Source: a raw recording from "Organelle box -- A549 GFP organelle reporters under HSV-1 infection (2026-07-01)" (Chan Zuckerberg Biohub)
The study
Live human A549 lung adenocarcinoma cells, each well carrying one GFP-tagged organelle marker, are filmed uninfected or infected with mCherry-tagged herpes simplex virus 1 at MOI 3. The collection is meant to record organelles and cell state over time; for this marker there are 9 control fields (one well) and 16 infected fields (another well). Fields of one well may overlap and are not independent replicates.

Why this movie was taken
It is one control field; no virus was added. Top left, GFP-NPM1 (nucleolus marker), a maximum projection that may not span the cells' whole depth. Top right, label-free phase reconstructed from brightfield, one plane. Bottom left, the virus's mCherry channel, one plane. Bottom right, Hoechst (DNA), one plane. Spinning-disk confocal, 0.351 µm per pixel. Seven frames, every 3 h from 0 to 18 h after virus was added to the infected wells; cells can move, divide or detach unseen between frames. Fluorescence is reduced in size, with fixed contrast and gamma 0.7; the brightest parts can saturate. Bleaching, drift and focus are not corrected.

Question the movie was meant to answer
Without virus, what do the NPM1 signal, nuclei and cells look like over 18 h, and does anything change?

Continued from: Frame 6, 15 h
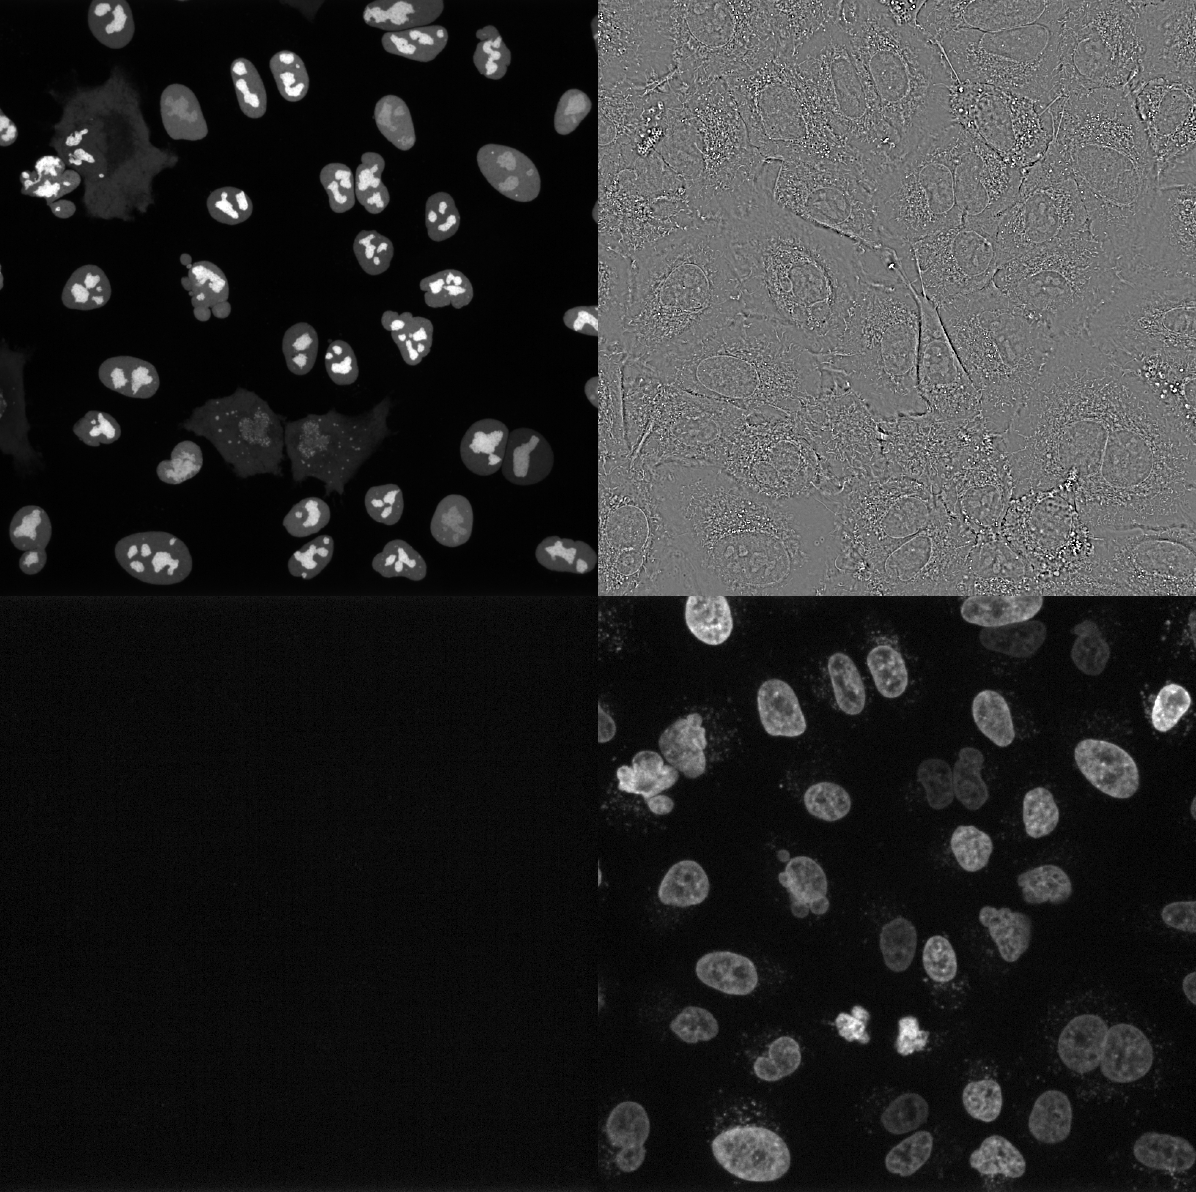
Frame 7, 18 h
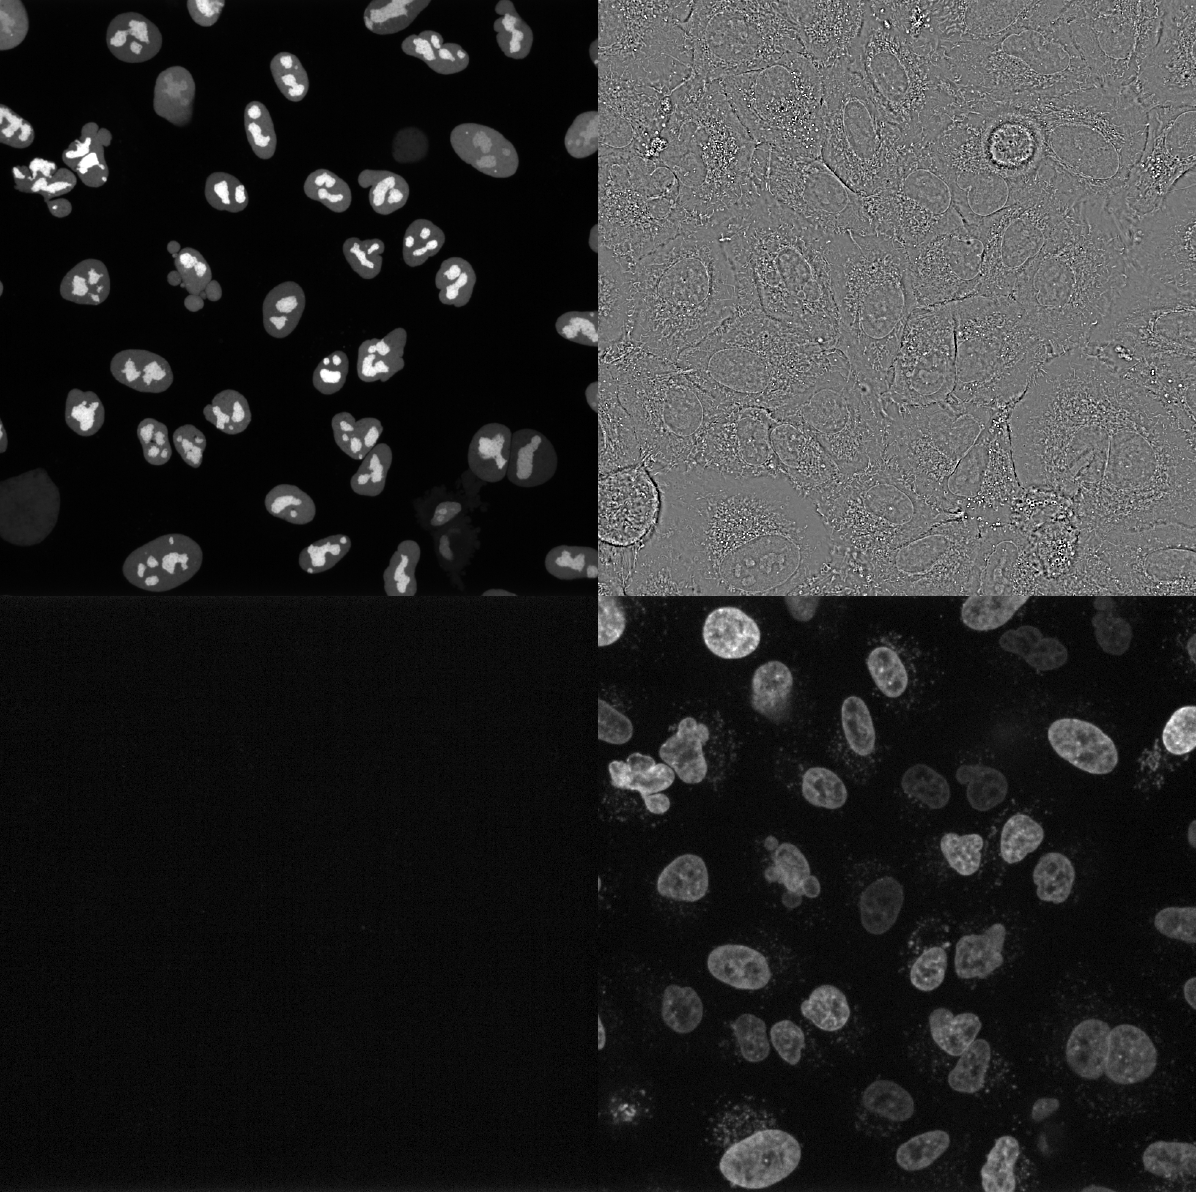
The culture keeps dividing without virus. The late-telophase daughters are gone; two lobed nuclei near their positions probably descend from them, with discrete nucleoli and cleared cytoplasm, so foci consolidated and NPM1 was re-imported within 3 h. Several nuclei with low-contrast NPM1 at 15 h have also changed. One is replaced by two thin nuclei amid cytoplasmic NPM1, probably just exiting mitosis, and another probably by the small pair beside the telophase site. A third lies where a lifted, round cell now has even NPM1 and little in-plane DNA. At about 14 µm across in GFP, with roughly a tenth of that nucleus's NPM1, it looks shrunken or only partly captured, so dying or detaching is at least as likely as mitosis.

Low nucleolar contrast is not in itself a sign of coming division. The first and third of these nuclei had been just as low since 0 h, three similar ones have persisted undivided throughout, and most other dividing nuclei had bright nucleoli in the preceding frame.

At the lower left edge, a larger rounded cell with uniform NPM1 and a small clump of condensed DNA is probably mitotic.

The sister that leaked at 15 h has regained its NPM1, so each sister has now leaked and recovered once. Over 18 h, uninfected cells show NPM1 dispersal, cytoplasmic release and budded nuclei, so none alone indicates HSV-1. Most interphase nucleoli stay irregular, and mCherry stays dark.

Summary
NPM1 concentrates in the nucleolar granular component but also exchanges with the nucleoplasm. Its distribution therefore reports both nucleolar organisation and whether the nucleus retains its contents. In most interphase cells irregular, multi-lobed nucleoli persisted for 18 h, as expected with ongoing ribosome production, though synthesis was not measured.

Division dominated the changes. Visible nuclei rose from roughly 25 to 45, partly perhaps by migration, and cells closed an open gap that covered about a fifth of the field. NPM1 filled a cell with scattered chromosomes at 9 h. It lay faintly on separating chromosome masses at 12 h, and sat on chromatin and in cytoplasmic dots at 15 h. New daughters at 9 h had fragmented nucleoli, fine nuclear granules and cytoplasmic NPM1; their likely counterparts at 12 h had fewer, larger nucleoli and clear cytoplasm, consistent with re-import and fusion.

Lobed interphase nuclei sometimes lost NPM1 to the cytoplasm reversibly. Of two lobed sisters, the tailed one retained NPM1 at 3 h, lost it by 6 h and recovered by 9 h; the other lost it at 15 h and recovered by 18 h. Each leak was seen once.

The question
Yes, things change, mostly through the cell cycle. Comparing 0 and 18 h shows that interphase nucleoli stay irregular and discrete while the culture becomes denser. The 9, 12 and 15 h frames show mitotic NPM1 dispersal and rebuilding. Frames at 6 and 15 h show leakage with uncondensed, lobed nuclei, and budding is present from 0 h. The mCherry channel shows no convincing cellular signal. I saw no clear culture-wide loss of viability, but a small, low-DNA rounded cell at 18 h could be dying, and a micronucleated cell that lost NPM1 from 0 to 6 h then disappeared.

The movie answers the question clearly for this field, but only partly as a general baseline. Three other fields of the same well also kept irregular nucleoli, divided and had dark mCherry, but their nuclear counts rose by anything from a fifth to four-fifths. They share one well, 3 h gaps make lineages inferential, and expression, bleaching and focus limit intensity comparisons.

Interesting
1. Lobed nuclei probably release NPM1 through transient envelope rupture, while nucleolar binding retains some. Blebbed nuclei in other cells rupture repeatedly and reseal within about 10 minutes (PMC13761373). Another uninfected field of this well likewise began with a heavily lobed nucleus amid cytoplasmic NPM1 that later cleared. Confidence is moderate to high for the two sisters, because the first lost NPM1 it had already retained and the second leaked long after division; it is low to moderate for the 0 h cell. Test with an NLS reporter, cGAS or BAF recruitment, and imaging every few minutes.

2. Two kinds of low-contrast NPM1 look alike in one frame. One nucleus dropped from a nucleolus-to-nucleoplasm ratio of about 3.6 to 1.8 between 6 and 9 h and was a pair by 12 h, as prophase would predict. Others stayed near 2 for 15 to 18 h, three of them undivided, with nucleoplasmic NPM1 as bright as or brighter than in most nuclei, which suggests weaker nucleolar partition rather than simply low expression. Confidence is moderate. A fall in contrast, not low contrast itself, is the candidate mitotic sign. Test with a cell-cycle reporter, nascent-rRNA labelling and endogenous NPM1 staining.

3. Dim Hoechst staining seems inherited: two separate dim nuclei each gave a probable pair by 12 h, and both pairs were still dim at 15 and 18 h. Hoechst-effluxing cells make up 10 to 18% of a cisplatin-resistant A549 derivative (PMC3756282), so heritable ABCG2 activity is plausible here; lower DNA content or focus could contribute. Confidence is low to moderate. Test with an ABCG2 inhibitor, transporter staining and fixed-cell DNA measurement.

